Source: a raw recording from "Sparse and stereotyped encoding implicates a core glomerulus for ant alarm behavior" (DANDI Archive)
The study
The authors image the antennal lobe, the brain's first smell centre, of living clonal raider ant workers (Ooceraea biroi) with two-photon microscopy, and ask how alarm pheromones are represented across its glomeruli and how alike this is between individuals. Alarm pheromones, general odorants and a paraffin oil control were given.

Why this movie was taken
It is one recording of many, here with the general odorant isopropanol (undiluted), given from 2.3 to 7.3 s. The ant is 92-99 days into adulthood; its olfactory sensory neurons express GCaMP6s (brighter when calcium rises), and their axons end in the glomeruli. Right antennal lobe; up is lateral, right is anterior, though the picture may be rotated or mirrored. Left panel: fluorescence, dim planes brightened. Right panel: rise over baseline (first two volumes), black 0% or less to white +150%; falls are not shown, and movement or depth drift can cause speckle, patches or bright edges. Each frame is a maximum projection of 8 of 33 planes, 15 µm apart, 35-140 µm deep, so depth is lost. Sideways movement was cancelled; bleaching was not corrected. 40 frames, about 1.2 s apart, 0 to 47.18 s; 0.385 µm per pixel.

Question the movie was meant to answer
Does calcium in the sensory axons change around the isopropanol stimulus, and if so where, when and for how long?

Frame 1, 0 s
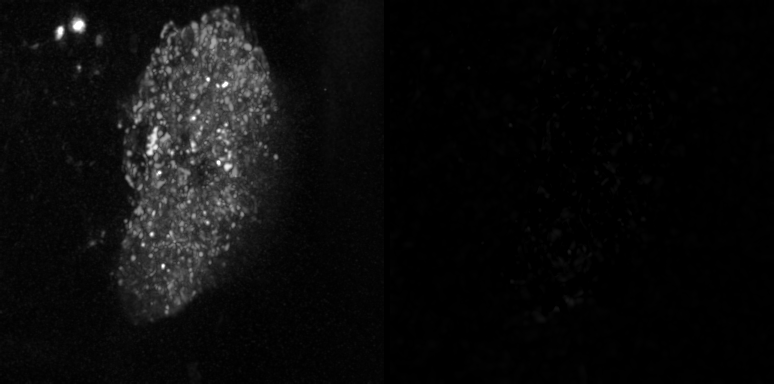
The sensory axons are at rest in the right antennal lobe, about 2 s before isopropanol arrives. Olfactory sensory neurons in the antenna send their axons here, and in insects generally, neurons sharing a receptor converge on the same glomerulus. There they synapse onto projection neurons, which carry the signal to higher brain centres, and onto local interneurons that can dampen or reshape it. Clonal raider ants have about 500 glomeruli (PMC11265976). Shared out over a lobe about 118 µm long, that leaves each one roughly 10 µm across, so the bright grains packed here, mostly only 1 to 2 µm wide, are probably axon bundles or terminals within glomeruli, overlaid from several depths, not whole glomeruli.

When an odorant activates a receptor, the neuron depolarises and fires, and calcium enters its axon terminals. GCaMP6s reports that calcium, not the transmitter release or the projection neurons' output. Isopropanol tests which glomeruli receive input from a general odorant, and whether that input ends with the odour or outlasts it; this sensor's slow decay will blur the offset.

Resting fluorescence already outlines the lobe, with a few very bright spots that could reflect dense axons, high expression, autofluorescence or raised resting calcium. The rise map is almost empty, with only faint scattered flecks. This volume helps define the baseline, so that emptiness is largely built in and cannot rule out ongoing activity.

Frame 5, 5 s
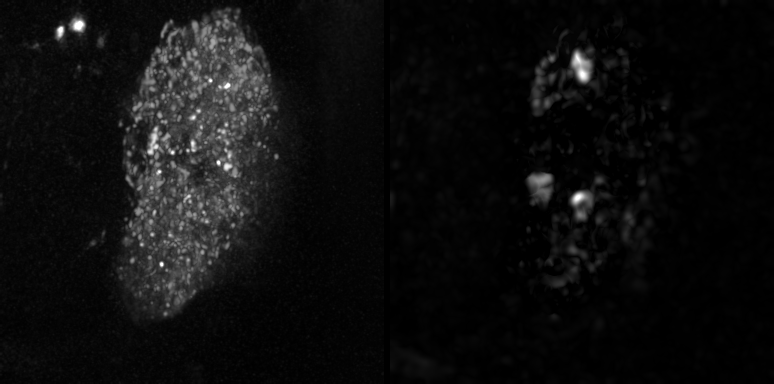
Isopropanol is now driving calcium into sensory axons at a few sites, not across the whole lobe. One compact site deep within the lobe's outline rises in the first volume after odour onset, with a smaller spot beside it, then stays in place and elevated through 5 s, as expected if axons of one or a few receptor types converge there and keep firing. That first volume overlaps the valve switch, when scattered rises also appear in the same ant's paraffin oil control, so its exact onset is less certain than its response: the control shows no comparable rise at this site.

A second strong site, near the nominally lateral end, appears only at 5 s and is about 7 by 13 µm, the size of one or two glomeruli. An arc of fainter units along the lobe's margin beside it rises in the same volume, and stays near zero in the control, so these are probably weaker responders. The lag of about two volumes exceeds the depth scan, so the lateral neurons may need more odour to build up, or may be released from presynaptic inhibition; these are guesses.

The patch at the lobe's posterior edge is less secure. A spot there flickered before the odour and faded before the broader patch appeared, and a resting bright cluster also dims, so it could reflect depth shift.

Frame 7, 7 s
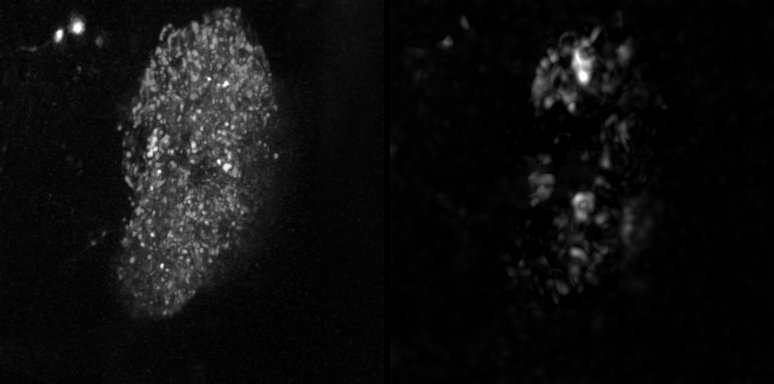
The sensory axons now show different time courses at different sites as the odour nears its scheduled end. The lateral site stays strongly raised through both new volumes and still climbs slightly. The interior site, which responded first, peaks at 6 s and weakens by 7 s. GCaMP6s decays slowly, so calcium entry there has probably fallen already, perhaps through receptor adaptation or through presynaptic inhibition, which GABA-releasing local interneurons provide in flies (PMC4994068). The lateral axons would be adapting less, or simply started later.

The response around the lateral site also grows. The marginal units beside it strengthen, and a small unit just medial to it switches on at 6 s. The paraffin oil control has no comparable rise at either place, so they are probably weaker or lower-affinity responders recruited as isopropanol builds up.

Weak rises in the nominally medial half are harder to assign. Bright objects outside the lobe also show rises at 6 and 7 s, which suggests tissue movement, and the control shows similar mottle there without odour. The patch at the lobe's posterior edge dims, and remains uncertain for the same reason.

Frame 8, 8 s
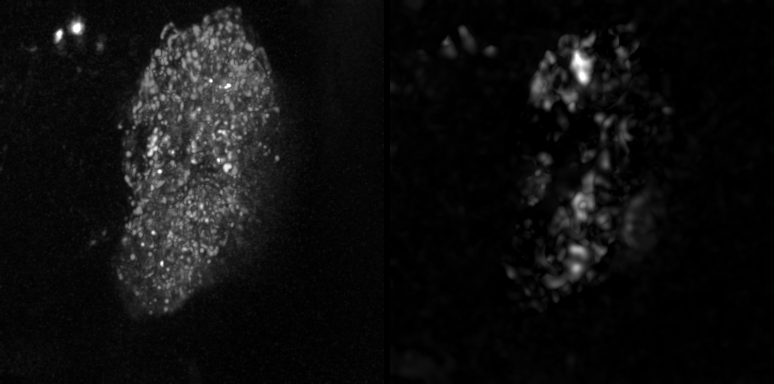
The lateral axons still hold high calcium in the first volume after the scheduled end of isopropanol, with no clear decline. That alone does not show continued firing, because residual odour around the antenna and the slow decay of GCaMP6s could each carry the signal this far. The marginal units beside the lateral site hold their rise too. The interior site persists at roughly its 7 s level, so its earlier weakening has slowed, and a narrow elongated unit beside it now brightens.

In the nominally medial half, an elongated unit brightens and a neighbour beside it becomes prominent. They may be late-responding axons, recruited by accumulated odour or released from presynaptic inhibition; the elongated one has no counterpart in the paraffin oil control. Tissue movement is still a rival. Thin loops have come into view along the lobe's margin while some resting bright spots fade, as a depth shift would cause, and the rises around the bright objects outside the lobe have spread.

The broad faint arc beyond the lobe's nominally anterior edge was already present during the odour and is weak or absent in the control. It could be a dim, deep responder as well as displacement. The posterior edge patch keeps fading, so it was at most a brief response.

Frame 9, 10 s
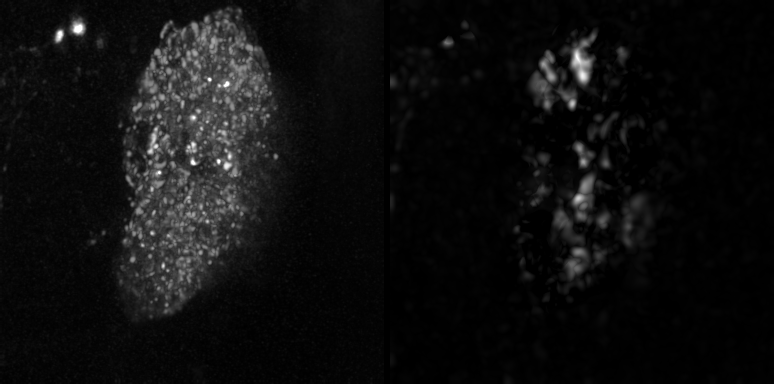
The lateral and interior axons still hold calcium about 2.4 s after the scheduled end of isopropanol, but it has begun to fall. The lateral site loses about a sixth of its rise in this volume and the interior site a little less, while the narrow elongated unit beside the interior site and the marginal units near the lateral site stay raised. Meanwhile, rises around the bright objects outside the lobe have shrunk and a thin loop at the lobe's margin has gone, so the tissue has probably shifted partway back. Persistence through that shift favours a real calcium signal at these sites. Lingering odour, continued receptor firing and slow GCaMP6s decay could all still sustain it.

The brightest medial units fade and change shape over the same interval, which fits either calcium clearance or the reversing movement. A new pair of spots mid-lobe is probably not late recruitment of axons, because it lies where very bright resting structures have just come back into view. The broad arc beyond the anterior edge persists although other signs of displacement shrink, so weak calcium in deep axons there remains possible.

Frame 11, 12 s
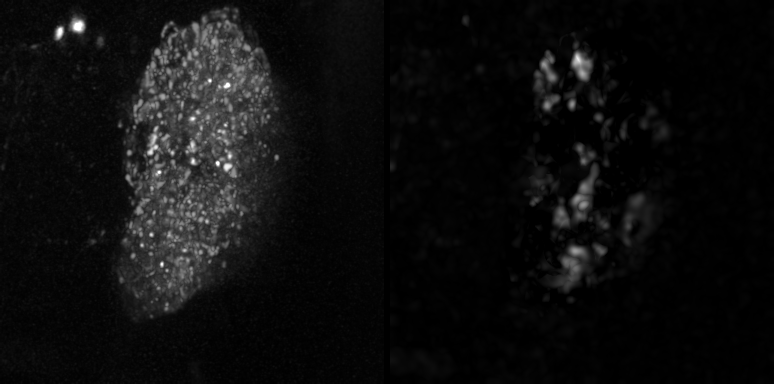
Calcium is now clearly falling in the responding axons, about 4.8 s after the scheduled end of isopropanol. The lateral site keeps its shape and place but dims through both new volumes, to about 60% of its level at 8 s. The interior site falls more slowly over this interval, but it had peaked earlier and is also near 60% of its peak. In mouse sensory neurons GCaMP6s signals from single spikes decay with a time constant of about 0.7 s (PMC5898788), so sensor decay alone poorly explains such slow fading. Residual odour or continued receptor firing could sustain calcium entry. Slow calcium handling in the terminals could also contribute: in fly sensory terminals, strong odours leave calcium raised well after the voltage response has ended (PMC4994068).

The interior site and the narrow elongated unit beside it persist even as the rises around bright objects outside the lobe almost vanish, strengthening the case for real calcium there. Beside the lateral site, the diffuse part of the marginal response fades but several compact units remain, as does the small unit just medial to it. One elongated medial unit stays raised as well, which makes it a candidate responder, although neighbouring medial rises keep changing shape. The patch beyond the anterior edge remains but is too faint to be secure.

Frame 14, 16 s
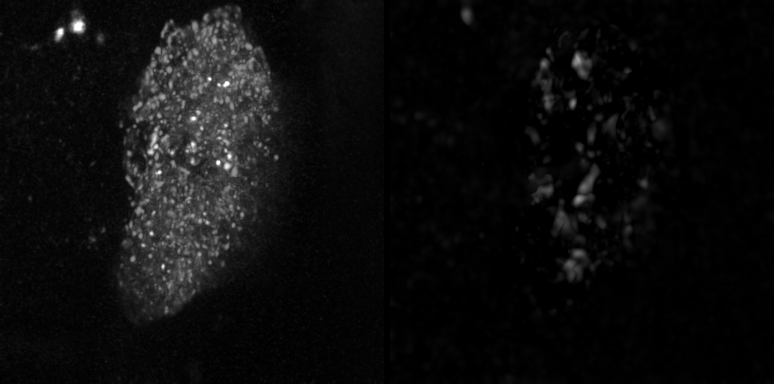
Calcium is now falling across most of the responding axons, yet several sites remain raised about 8.4 s after the scheduled end of isopropanol. The lateral site dims gradually while keeping its shape and place, and a compact unit just medial to it persists as well, strengthening its case as a responder. The interior site still has its round core at 15 s, then dims and changes outline at 16 s, while the elongated unit beside it fades more slowly. Clearance is probably outpacing entry, with residual odour or continued receptor firing prolonging the tail beyond GCaMP6s decay; bleaching could steepen the fall.

The 16 s volume needs caution, because thin outlines and flecks spread through the lobe and a bright object outside it rises again, suggesting renewed displacement. That could explain the core's abrupt change and the mottled patch at the posterior edge, which flickers. The medial rises shrink, and the patch beyond the anterior edge mostly disappears after fluctuating, so neither shows a secure calcium response.

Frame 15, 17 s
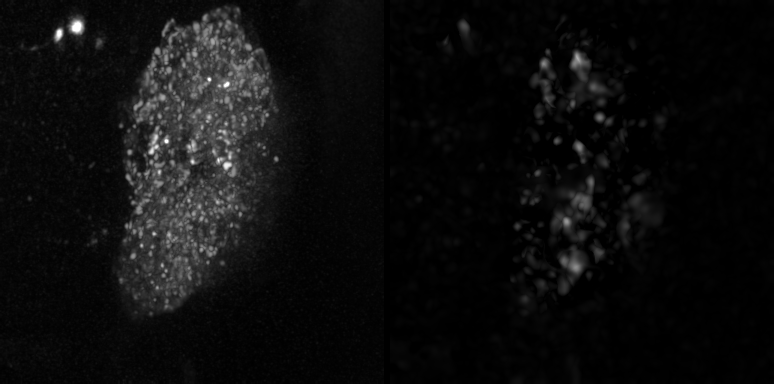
The lateral axons still hold raised calcium about 9.6 s after the scheduled end of isopropanol, but tissue displacement now dominates the other changes. The lateral site keeps its place and much of its brightness, so its slow tail continues, while the compact unit just medial to it dims.

Rises reappear as many small spots and diffuse patches through the nominally medial half. A second wave of odour-driven input is unlikely: resting structures there change at the same time, the medial edge of the lobe shifts, rises around the bright objects outside it spread, and the patch beyond the anterior edge returns. Probably the lobe has moved in depth, bringing different axons into the sampled planes.

The elongated interior unit breaks into a blotchy cluster with a narrow upper part, too abruptly for calcium clearance alone, so its decay cannot be read from this volume. The posterior patch shrinks to scattered spots, supporting its reading as unstable rather than as a responder.

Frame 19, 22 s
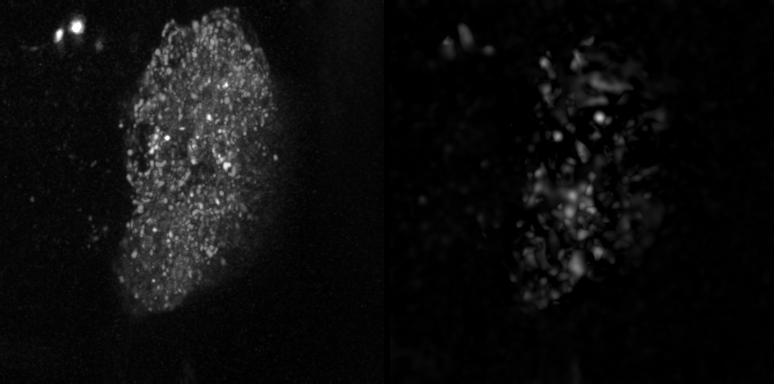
The lateral axons' response is now mostly gone about 14.5 s after the scheduled end of isopropanol, though the lobe is moving too much to time its return to rest. The lateral site weakens by 19 s, partly recovers at 21 s, then shrinks to a faint remnant as streaks spread beside it. Calcium clearance probably underlies the longer decline, while the brief recovery fits tissue movement better than renewed receptor firing.

Rises in the medial half also thin out at 19 s, return at 21 s and become a dense mottle at 22 s. Resting bright spots near the lateral site disappear and appear in that same volume, and rises persist around objects outside the lobe, so I would not read this as a new wave of input.

A compact round unit farther medial, about 12 µm from the small unit that responded during the odour, stays in place throughout, even at 19 s. It was dark for most of the odour and is brightening now while true responders fade, and a bright resting spot lies there, so displacement is more likely than a long-lasting response. A similar isolated spot appears about 4 µm from this place in the same ant's paraffin oil control. The interior cluster's decay remains unreadable.

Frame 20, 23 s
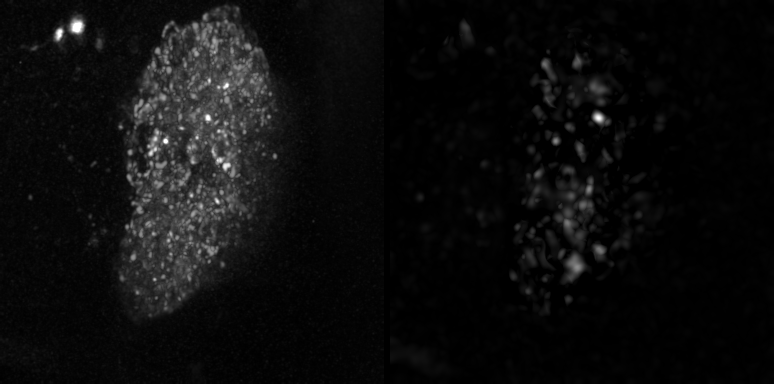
The sensory axons show no new odour-driven input about 15.7 s after the scheduled end of isopropanol. The lateral axons keep only a dim, diffuse rise, and the streaks beside it have mostly gone within one volume, which fits displaced tissue settling back better than calcium clearing from separate axons. The medial mottle also thins as rises around the bright objects outside the lobe shrink, supporting the earlier reading that it was not a wave of receptor firing.

The compact round unit medial to the lateral site does the opposite and becomes the brightest rise in the lobe. A very bright resting spot sits exactly there. Real calcium entry would brighten both panels, but so would a dense or strongly expressing axon bundle moving into a sampled plane. So long after the odour, with a similar small spot nearby dimming and a comparable spot in the paraffin oil control, displacement is probably the main cause, though local spontaneous activity remains possible. Nothing ties it to isopropanol.

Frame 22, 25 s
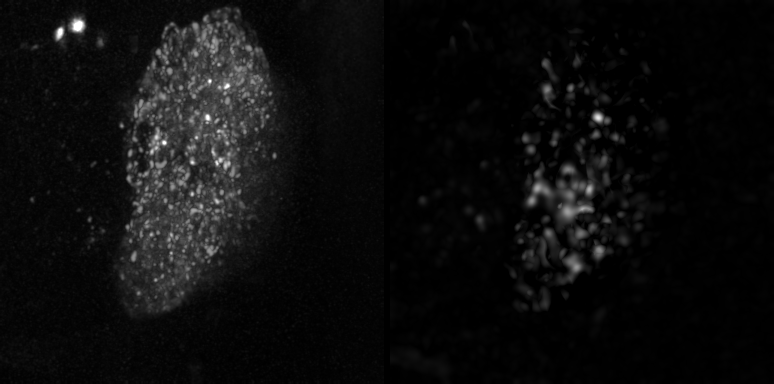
The lateral axons no longer show a rise about 18 s after the scheduled end of isopropanol, but this does not give a reliable time for their recovery. The diffuse lateral patch brightens at 24 s together with the bright objects outside the lobe, and both almost vanish by 25 s. That shared rise and fall fits tissue displacement better than a new burst of firing followed by calcium clearance. The axons may be back at rest, or partly out of the sampled planes.

A broad cluster of mid-lobe axons instead brightens through both volumes, even as the outside objects fade. Delayed calcium entry, through spontaneous firing or released inhibition, is therefore possible. However, the cluster is blurred and irregular rather than glomerulus-shaped, nearby resting spots dim, and small objects beyond the posterior edge also rise, so uneven depth shift is more likely.

The compact unit medial to the lateral site dims slightly but stays over its bright resting spot, leaving its cause unresolved.

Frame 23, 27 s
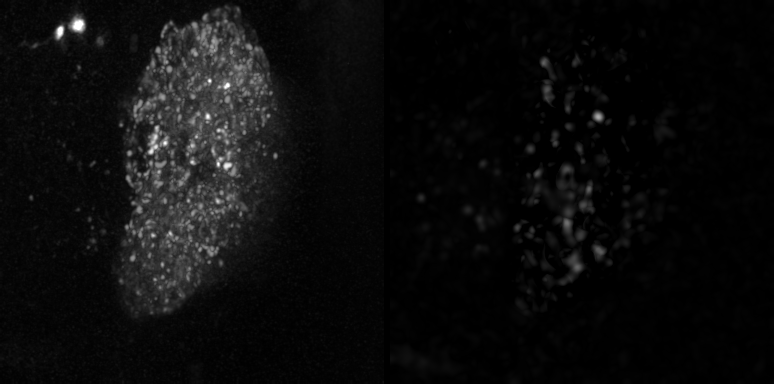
The mid-lobe axons lose most of their apparent rise within one volume, about 19.3 s after the scheduled end of isopropanol, which argues against a late wave of receptor firing. After a strong calcium rise, GCaMP6s usually fades more gradually. Bright resting structures also reappear on both sides of mid-lobe just as the cluster collapses, so the tissue has probably moved back in depth, strengthening the earlier reading of uneven displacement.

What remains there is a faint ring with a dark centre and a few short streaks. Sensory axons in some ants favour the glomerular rim, but here a ring could equally come from a unit shifting through the sampled planes.

The compact unit medial to the lateral site survives while most of its neighbours fade, but it too loses about a third of its rise in this volume. Spontaneous activity remains possible, but it still lies over a resting spot and drops together with the rest of the lobe, which fits displacement. The lateral site shows no renewed rise.

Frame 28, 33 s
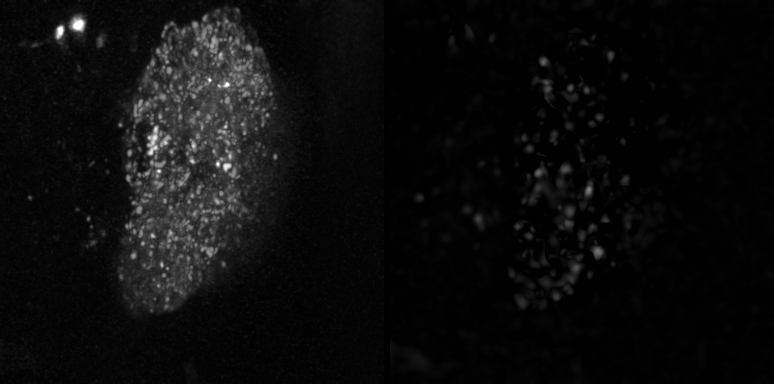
The sensory axons show no sign of a renewed odour response about 25 s after the scheduled end of isopropanol; tissue displacement probably drives most of the changes. Rises across the middle and medial lobe build up by 29 s, nearly vanish at 30 s, return at 31 s and weaken slightly by 33 s. GCaMP6s decays too slowly for so many axons to lose and regain calcium together within single volumes. The emptiest volume, at 30 s, is also the one whose resting structure best matches the start. The same outlines return too, including a pointed mid-lobe unit and its ring-like neighbour, as if the lobe alternates between two positions.

The compact unit medial to the lateral site dims at 29 and 30 s, brightens at 31 s and dims again by 33 s, when its bright resting spot has also largely gone. It therefore follows the lobe's position, not the odour. One small site at the anterior edge of the medial half survives even at 30 s, so sustained calcium there remains possible, as does steady drift. The lateral site shows only weak, scattered flecks.

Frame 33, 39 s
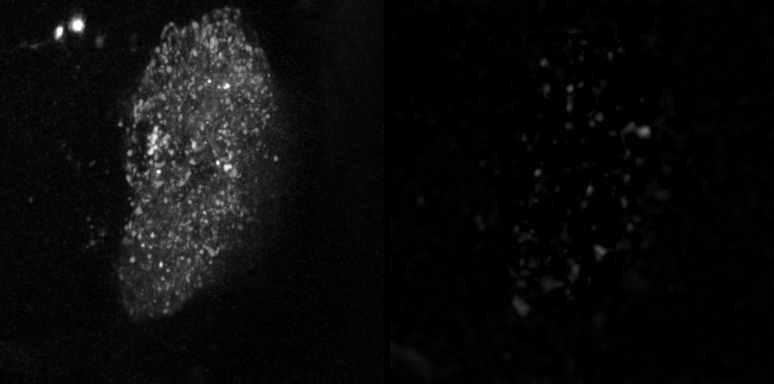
The sensory axons still show no renewed response to isopropanol about 31 s after its scheduled end, and the lateral site does not regain a sustained rise. The mid-lobe and medial rises shrink by 35 to 36 s, return almost everywhere in the single volume at 38 s, then collapse by 39 s. The same pointed unit and ring-like neighbour return in that volume, along with spots beyond the posterior edge, which again fits the lobe alternating between depths better than firing.

One small group at the anterior margin behaves differently. It appears faintly at 36 s and strengthens through 39 s, even as its neighbours fade. Spontaneous receptor firing could raise calcium there, but its curved, tailed shape could also be a bundle or glomerular rim drifting into a sampled plane, and a dim edge exaggerates small changes.

The site at the anterior edge of the medial half persists in both apparent positions, though it varies. It has come and gone in this way since about 6 s, and it almost vanished at 16 s, so this is not a rise that began late. Repeated displacement explains such switching better than sustained calcium, and its course does not follow isopropanol.

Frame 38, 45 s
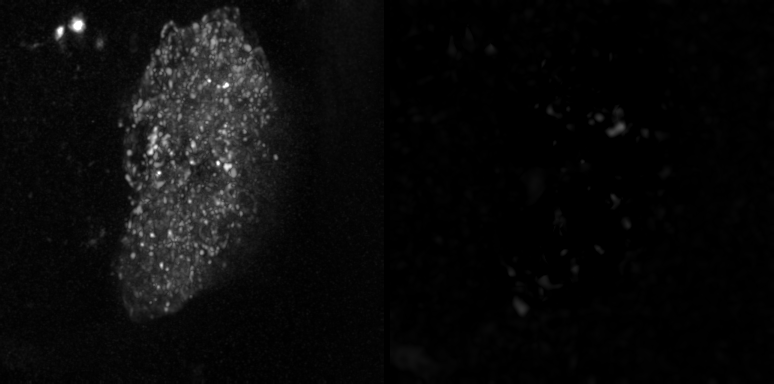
The sensory axons still show no renewed, lobe-wide response about 37 s after the scheduled end of isopropanol. Rises across the middle and medial lobe return at 40 s, collapse at 41 s, partly rebuild by 44 s and nearly vanish at 45 s. That is too abrupt for GCaMP6s clearance, and streaks near the bright objects outside the lobe by 45 s again point to displacement.

The anterior group is more stable. A crescent-shaped unit joins the marginal one and both hold through 41 s while the rest of the lobe fades. The innermost of the three compact spots is not new: it is the same compact unit, over a bright resting spot, that has come and gone since 17 s. Spontaneous firing in a few receptor types could light the other two, but at 45 s the marginal unit almost disappears in one volume while the crescent persists, so depth shift probably contributes. Their late onset gives little reason to link them to the odour.

The site at the anterior edge of the medial half shrinks to a faint streak at 45 s, further weakening the case for sustained calcium there. The lateral site stays quiet.

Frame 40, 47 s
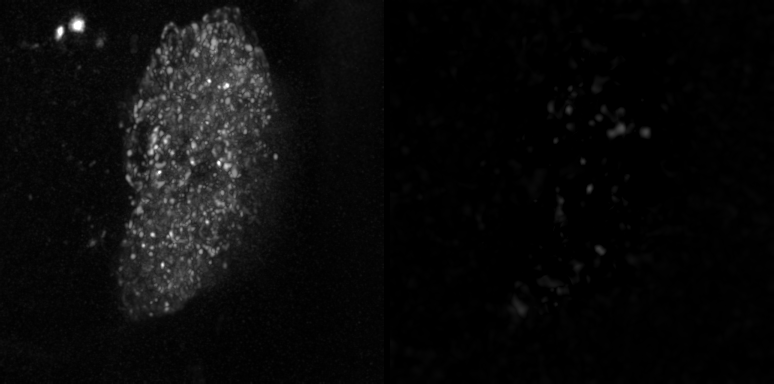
The sensory axons end the recording with no renewed response to isopropanol, about 40 s after its scheduled end. Mid-lobe and medial rises return densely at 46 s and collapse by 47 s, again too fast for GCaMP6s clearance and best explained by displacement.

The anterior marginal unit, almost gone at 45 s, becomes one of the brightest at 46 s and keeps less than half of that rise at 47 s. Such switching favours depth shift over spontaneous firing, although its crescent-shaped neighbour holds throughout and could carry real calcium. The site at the anterior edge of the medial half regains a compact spot, so its shrinkage at 45 s was probably displacement too. The lateral site shows only weak flecks.

Overall, the secure evidence is a localised calcium rise in lateral and interior axons during the odour, outlasting it by at least several seconds. Marginal units beside the lateral site and a small unit just medial to it follow the same course, and none of these sites shows a comparable rise in the same ant's paraffin oil control. Movement hides their exact recovery, lobe fluorescence has fallen by about 14%, which lowers any late rise, and this map cannot show odour-driven falls.

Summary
Olfactory sensory neurons carry odour signals from the antenna into the antennal lobe. There, axons are thought to sort by receptor type into glomeruli, and GCaMP6s reports their calcium. Before isopropanol the rise map is almost empty, partly because those volumes set the baseline. A compact interior site rises in the first volume after onset, about 2.4 s. A strong lateral site, about 7 by 13 µm, and fainter marginal units beside it join by 5 s, and a small unit just medial to it at 6 s. The interior site peaks at 6 s and the lateral site at about 8 s, so responding axons differ in timing.

All outlast the scheduled odour end at 7.3 s. The lateral site begins to fall at about 10 s, is below half its peak by 13 s, mostly gone by 22 s, and shows almost no rise at 25 s. The interior site is readable only until about 16 s. Residual odour, continued firing, slow calcium clearance from terminals and slow sensor decay could all prolong these signals.

From 17 s, repeated mid-lobe and medial rises appear and collapse within single volumes. They are strongest when the resting structure least resembles the start, so displacement in depth explains them best. No renewed odour response is evident by 47 s.

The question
Yes, in part. Calcium rises in sensory axons after isopropanol arrives, most securely at one interior and one lateral site, with weaker responders around the lateral site. Onsets appear between 2.4 and 6 s, and 5 to 10 s show the sites best; the 10 s volume matters because they persist as movement artefacts shrink. In the same ant's paraffin oil control these sites show no comparable rise, but scattered rises do appear at valve opening and recurring mottle later. So the lateral and interior rises depend on the odour, while the late mottle does not. The lateral rise outlasts the odour by at least 8 s, with a weaker remnant until about 22 s. The interior rise outlasts it by about 8 s, then becomes unreadable.

Exact duration, glomerulus number and medial responders remain unresolved because of depth shifts; one elongated medial unit, raised from about 5 to 15 s and absent in the control, is the best candidate. Lobe fluorescence drops by about 9% by 25 s, which can hide a weak tail, and falls cannot be seen. Of two other ants of similar age given undiluted isopropanol, one shows a similar lateral pair of patches and the other a much broader response, so one animal does not define the map. In separate work, 48% isopropanol gave very broad responses in young ants that shrank greatly with age (PMC11265976); a restricted pattern in a 92-99-day ant fits that, but this movie cannot test it.

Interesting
1. Interior axons respond about two volumes before lateral axons and peak sooner, although by 12 s both have fallen to about 60% of peak. This could reflect receptor sensitivity, adaptation or presynaptic inhibition. I am fairly sure of the order, less sure of the exact first onset because it coincides with valve opening, and unsure of the cause. Repeat trials with faster single-plane imaging, a concentration series and GABA-receptor blockers could separate these.

2. Lateral calcium fades over several seconds after the odour's scheduled end, apparently more slowly than GCaMP6s decay alone would allow. Lingering vapour or continued firing could sustain it, but so could slow calcium handling: in flies, strong odours leave calcium in sensory terminals raised after the voltage response there has ended (PMC4994068). I am fairly sure of the tail, and unsure of its source. A photoionisation detector at the antenna, antennal recordings, and voltage imaging or a faster sensor in the terminals would help.

3. A small anterior group rises from about 36 s, and its crescent-shaped member persists while neighbours fluctuate. It could be spontaneous input to a few receptor types, but a drifting glomerular rim is at least as likely; the control also shows a lasting bright spot elsewhere in the lobe without odour. My confidence is low. Imaging without odour, alongside a calcium-insensitive fluorophore and with three-dimensional registration, would test this.

